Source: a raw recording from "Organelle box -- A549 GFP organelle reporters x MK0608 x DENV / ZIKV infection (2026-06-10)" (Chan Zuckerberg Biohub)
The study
Live human A549 lung adenocarcinoma cells carrying one GFP organelle marker and one mCherry virus reporter are filmed with or without dengue or Zika virus, and with MK-0608 (an inhibitor of viral genome replication) or its solvent DMSO.

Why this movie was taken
It is one of 16 fields of well D6, Zika virus plus 30 µM MK-0608; fields may overlap and are not independent replicates. Comparison wells with this marker are Zika plus DMSO, uninfected plus MK-0608, and uninfected plus DMSO. Top left: GFP-G3BP1 (stress granule marker), maximum projection that may not span the whole cell depth. Top right: label-free phase, one plane. Bottom left: mCherry pAL17, a ZIKV translocation sensor; from general knowledge, such sensors are anchored in the endoplasmic reticulum and move into the nucleus once cut by the viral protease. Bottom right: merge, GFP green, mCherry magenta. Spinning-disk confocal, 0.352 µm per pixel, gamma 0.7, fixed contrast; the brightest parts can saturate. Four frames at 0, 6, 12 and 18 h after the first, which was a few hours after virus addition; dose not given. Cells can move, divide or detach unseen between frames. Bleaching, drift and focus are uncorrected.

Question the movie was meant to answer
In Zika-exposed cells given MK-0608, do the distributions of G3BP1 and the sensor, or cell shape and number, change over 18 h, and how?

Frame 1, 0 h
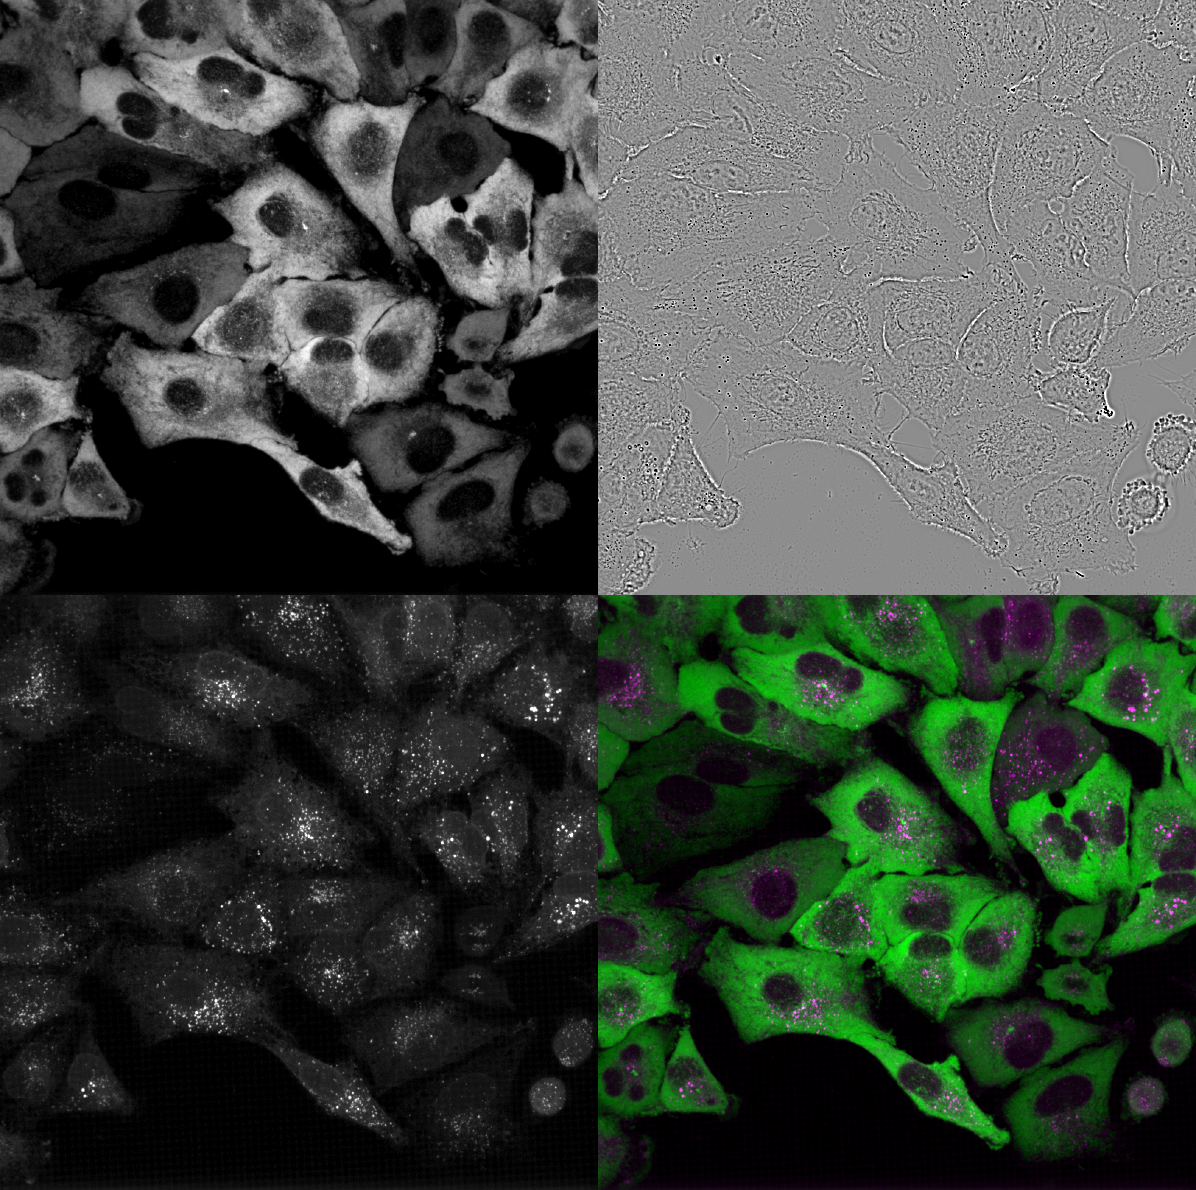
These A549 epithelial cells report on two steps of a possible Zika infection. G3BP1 is an RNA-binding protein that normally stays dispersed in the cytoplasm; when translation initiation stalls, it condenses with released mRNA into stress granules, a response Zika is known to blunt in other work (arsenite-induced granules, PMC6613768). The pAL17 sensor should stay on ER membranes until the viral NS2B-NS3 protease cuts it and frees mCherry to enter the nucleus. MK-0608, a nucleoside analogue, blocks the viral polymerase (PMC4862633), so incoming genomes might still be translated but should not be amplified to make much protease.

At this early point the cells look largely unstressed and some are probably dividing. Beside the open space, two small, equally dim cells lie against each other with flattened nuclei parallel to their shared border and sensor puncta in matching rows, as expected of daughters that have just separated. G3BP1 fills the cytoplasm smoothly and is low in nuclei; its level varies from cell to cell, probably through uneven expression. A few cells hold one or two small bright juxtanuclear spots, unlike the many scattered granules of a full stress response. The sensor is a dim haze plus puncta clustered beside nuclei, perhaps mCherry accumulating in lysosomes, and no nucleus is clearly filled with it, so protease activity is not evident. Most cells are spread and in contact beside a cell-free area; several appear multinucleate, and two at its edge are rounded and covered in blebs, either dividing, poorly attached or dying.

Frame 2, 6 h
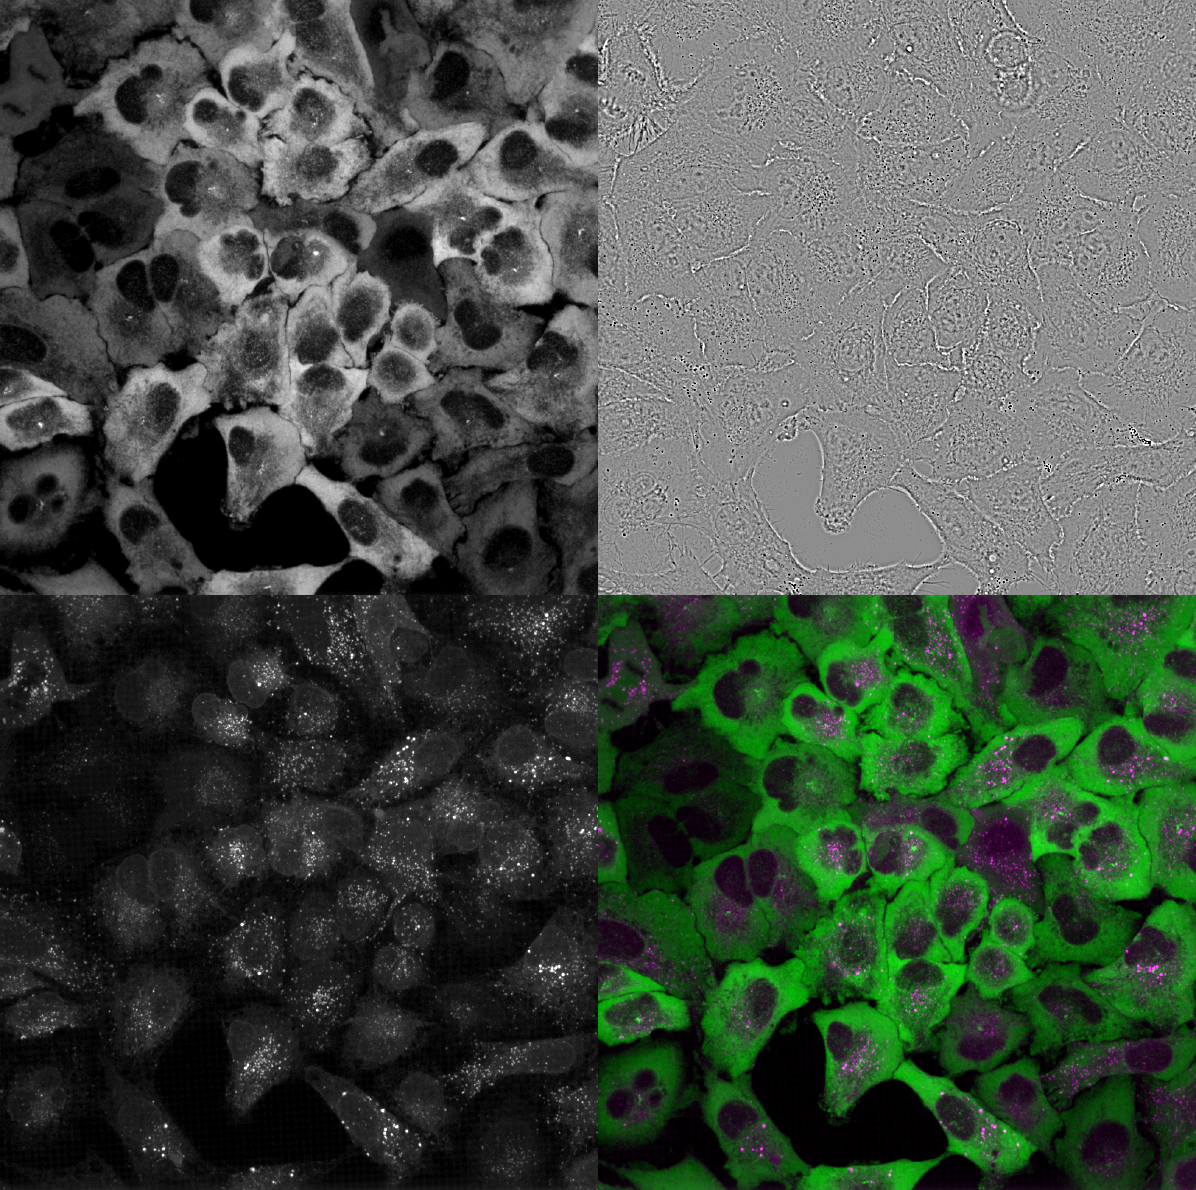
The cells are still growing and spreading rather than succumbing to infection. Their largest open area within the field has shrunk from about 6,900 to 1,700 µm², leaving a smaller gap with one cell protruding into it, and more, smaller cells now share the field. Division probably contributes, as does migration from outside: a matched pair of small, compact cells lies near the remaining gap and could be daughters, perhaps the pair seen at 0 h, and a rounded, touching pair in phase could be another, though none was caught dividing. The two rounded edge cells can no longer be identified, so they may have respread, moved or detached.

G3BP1 remains smooth in the cytoplasm and low in nuclei. Single or paired juxtanuclear spots persist, without scattered granules, so they may be small local assemblies rather than a full stress response. Several nuclei are lobed or multiple, as some were before.

The sensor still forms perinuclear puncta. Most visible nuclei are faint discs near the level of the surrounding haze, and the few that reach about twice it are matched by occasional nuclei in the uninfected wells, so they do not indicate cleavage. That fits MK-0608 limiting protease production, but also uninfected cells or too early a time.

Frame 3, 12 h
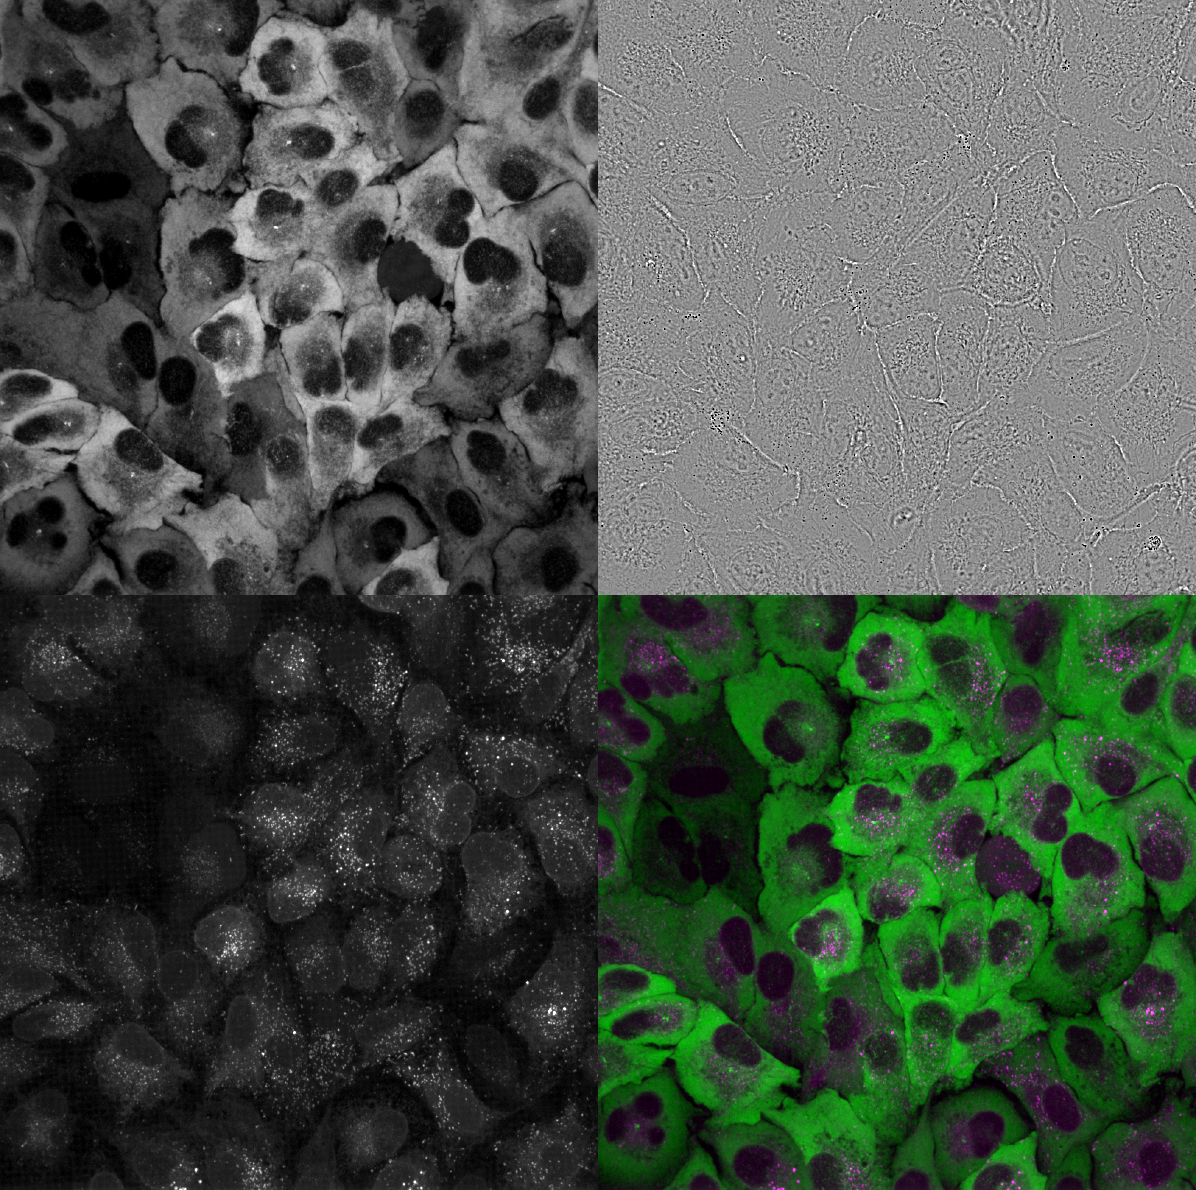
The epithelial cells have completed the sheet: their edges now meet where the last gap was, and no broad rounding or loss accompanies this closure. Spreading and migration probably did most of the work, with division possibly adding cells. A multinucleate cell near the sheet's lower left keeps its separate nuclei, so this state is tolerated for at least these hours.

One low-expressing cell in the crowded centre is now compact, with G3BP1 spread evenly and no dark nucleus. It could be in mitosis, with its nuclear envelope broken down, or rounding up before death; phase does not settle which.

Elsewhere G3BP1 stays smooth, with only the few juxtanuclear spots, so no widespread stress-granule response has developed. Sensor puncta are finer and dimmer; the uninfected wells show the same loss, so virus is not needed to explain it, and turnover, bleaching or focus may. Some nuclei stand out as smooth, faint discs, sometimes above nearby cytoplasm, but without strong filling. In untreated Zika wells at this time, many nuclei are already several times brighter than their cytoplasm and many cells hold G3BP1 granules. Cells here are therefore not at that stage, either because MK-0608 is holding replication back or because few of them are infected; limited cleavage cannot be excluded.

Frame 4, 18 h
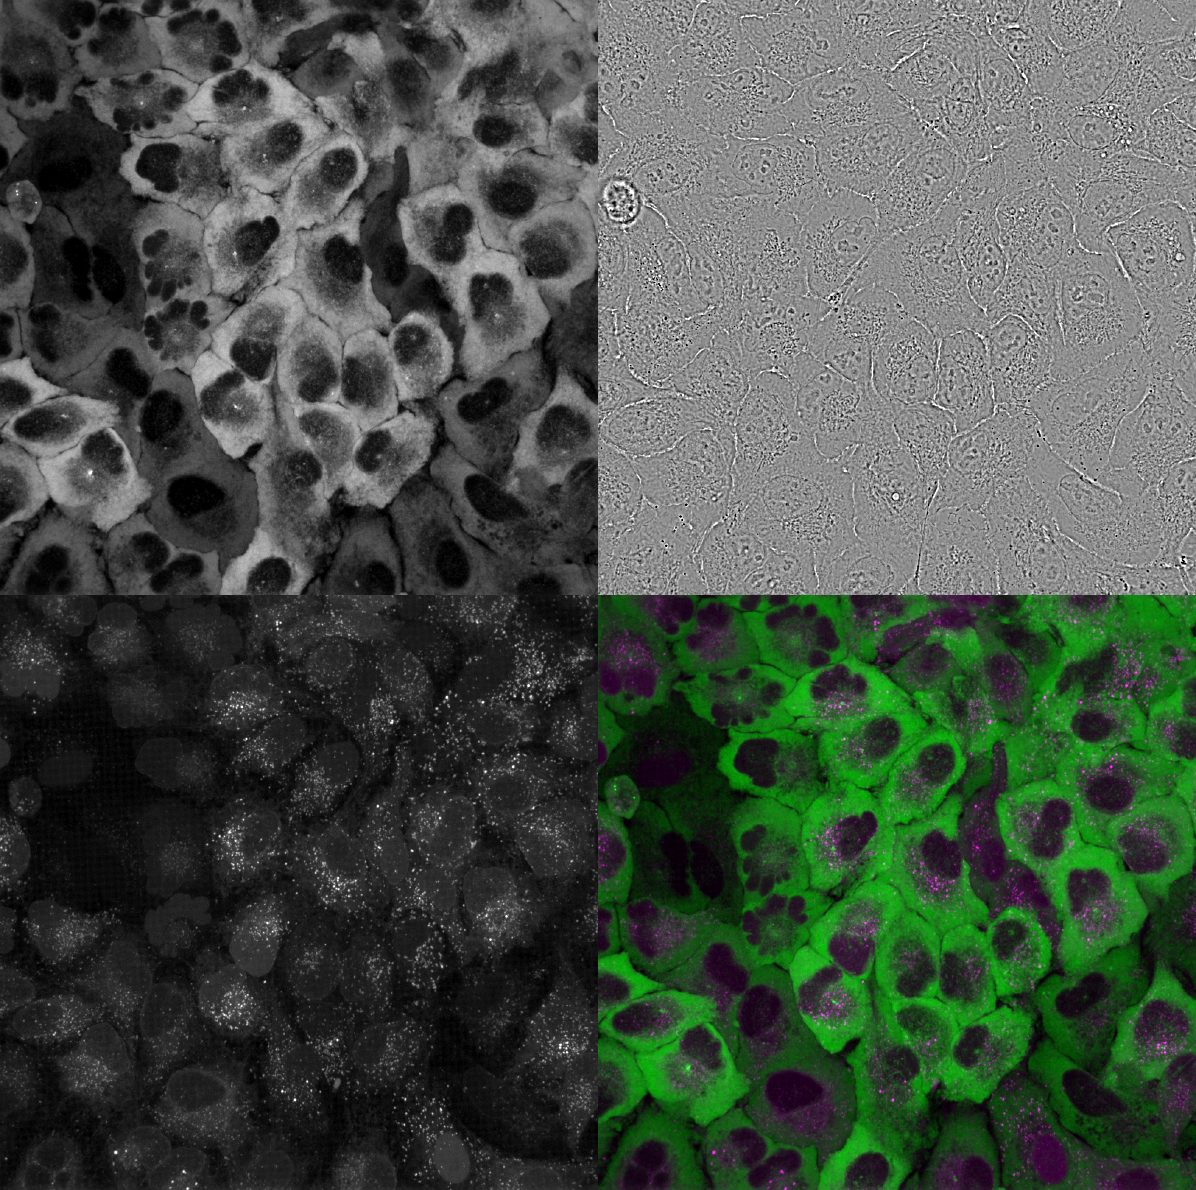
The sheet remains alive and is still dividing, but some divisions may be going wrong. Where the compact, low-expressing cell lay, there are now two similarly dim, elongated cell bodies, each with a nucleus, squeezed between brighter neighbours, which favours mitosis over death for that cell. To their left, two neighbouring cells carry clusters of small nuclear lobes where one large, lobed-nucleus cell lay at 12 h; they are probably its daughters after faulty chromosome segregation. Similar nuclei near the top could be new or carried in by migration. Drug, virus or pre-existing instability could explain them; lobed and multiple nuclei also occur in the uninfected wells.

G3BP1 stays smooth, with only small spots, often in the nuclear hollow where a centrosome might sit. Stress granules have not become widespread. A minority of nuclei now hold roughly two to three times the sensor haze of their cytoplasm: a smoothly filled one near the lower right is the clearest, and some nuclei at the left and upper left, including lobed ones, are weaker examples. Limited cleavage is plausible in these cells, though the weak discs in low-expressing cells are less secure. Most other nuclei stay near their cytoplasm and perinuclear puncta persist, so widespread cleavage is not evident by 18 h. One small rounded body at the left edge, holding several bright G3BP1 spots, may be a dying cell; there is no general loss.

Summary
The system pairs two reporters in living epithelial cells. G3BP1 condenses into stress granules when translation initiation stalls, and the sensor should leave the ER for the nucleus when Zika's protease cuts it. MK-0608 should limit genome copying, and so protease supply.

At 0 h, spread cells bordered open space, a small matched pair looked newly divided, G3BP1 was smooth with a few juxtanuclear spots, and sensor lay in perinuclear puncta. By 6 h the largest gap had shrunk by about three quarters and more, smaller cells shared the field; by 12 h the sheet was continuous. Spreading and migration probably closed it, with division adding cells. A compact cell at 12 h was replaced by two similarly dim cells at 18 h, which suggests division. Clustered, lobed nuclei were conspicuous by 18 h. The sensor puncta became finer and dimmer, and by 18 h a minority of nuclei held roughly two to three times their cytoplasm's haze. Widespread stress granules, widespread nuclear filling and general cell loss did not appear.

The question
In this field, cell shape and number changed: cells spread, packed together and became more numerous (0, 6 and 12 h), and lobed nuclei became prominent (18 h). G3BP1 hardly changed, staying smooth with sparse juxtanuclear spots in all four frames. The sensor changed modestly: puncta were finer by 12 h, as in uninfected wells, and at 18 h a few nuclei, most clearly one near the lower right, were filled above their cytoplasm, so cleavage in a minority of cells is plausible.

The comparison fields sharpen this. Among nuclei that could be outlined cleanly (which leaves out most lobed ones), 2 of 30 here exceeded twice their cytoplasm at 18 h, against none in one field each of the two uninfected wells and about 70 to 75% in two untreated Zika fields, where many cells also held G3BP1 granules. Another field of this same treated well, however, reached about 63% with granules in some cells, and rose mainly from 12 h, whereas filling in untreated Zika was already growing at 6 h. The well was therefore probably infected, and these few fields fit MK-0608 delaying rather than abolishing infection. This quiet field cannot represent the whole well, and it cannot separate drug action from few infected cells; one well per condition gives no replication.

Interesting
1. Lobed nuclei often curve around a hollow holding a G3BP1 spot. Faulty mitosis could cause this, as could pulling by microtubules at the centrosome; in other work Zika builds a ring-shaped compartment with microtubules organised at its core (PMC8699624). Lobed nuclei also occur in the uninfected wells, so virus is not required, although it might add to them. The shape is clear but its cause is not. Frequent imaging with DNA, tubulin and viral-antigen labels across all four wells would separate these.

2. The juxtanuclear G3BP1 spots may be centrosomal pools rather than stress granules. Uninfected cells carry the same spots, and the granules in untreated Zika cells look different, being many and scattered. I am fairly sure they are not a stress response to infection, less sure of their identity. Co-staining for pericentrin, TIA1 and poly(A) RNA, with arsenite and cycloheximide treatments, would test this.

3. Sensor puncta become finer and dimmer while a few nuclei fill. The two probably have separate causes: the puncta also dim in uninfected wells, pointing to turnover, dilution by division, bleaching or focus, whereas the clearest filled nucleus resembles the weaker ones in untreated Zika wells and may mark cleavage. Confidence is moderate for the first and low for the second. Lysosome labelling, an uncleavable sensor, a protease inhibitor and nuclear-to-cytoplasmic ratios followed in single cells would distinguish them.

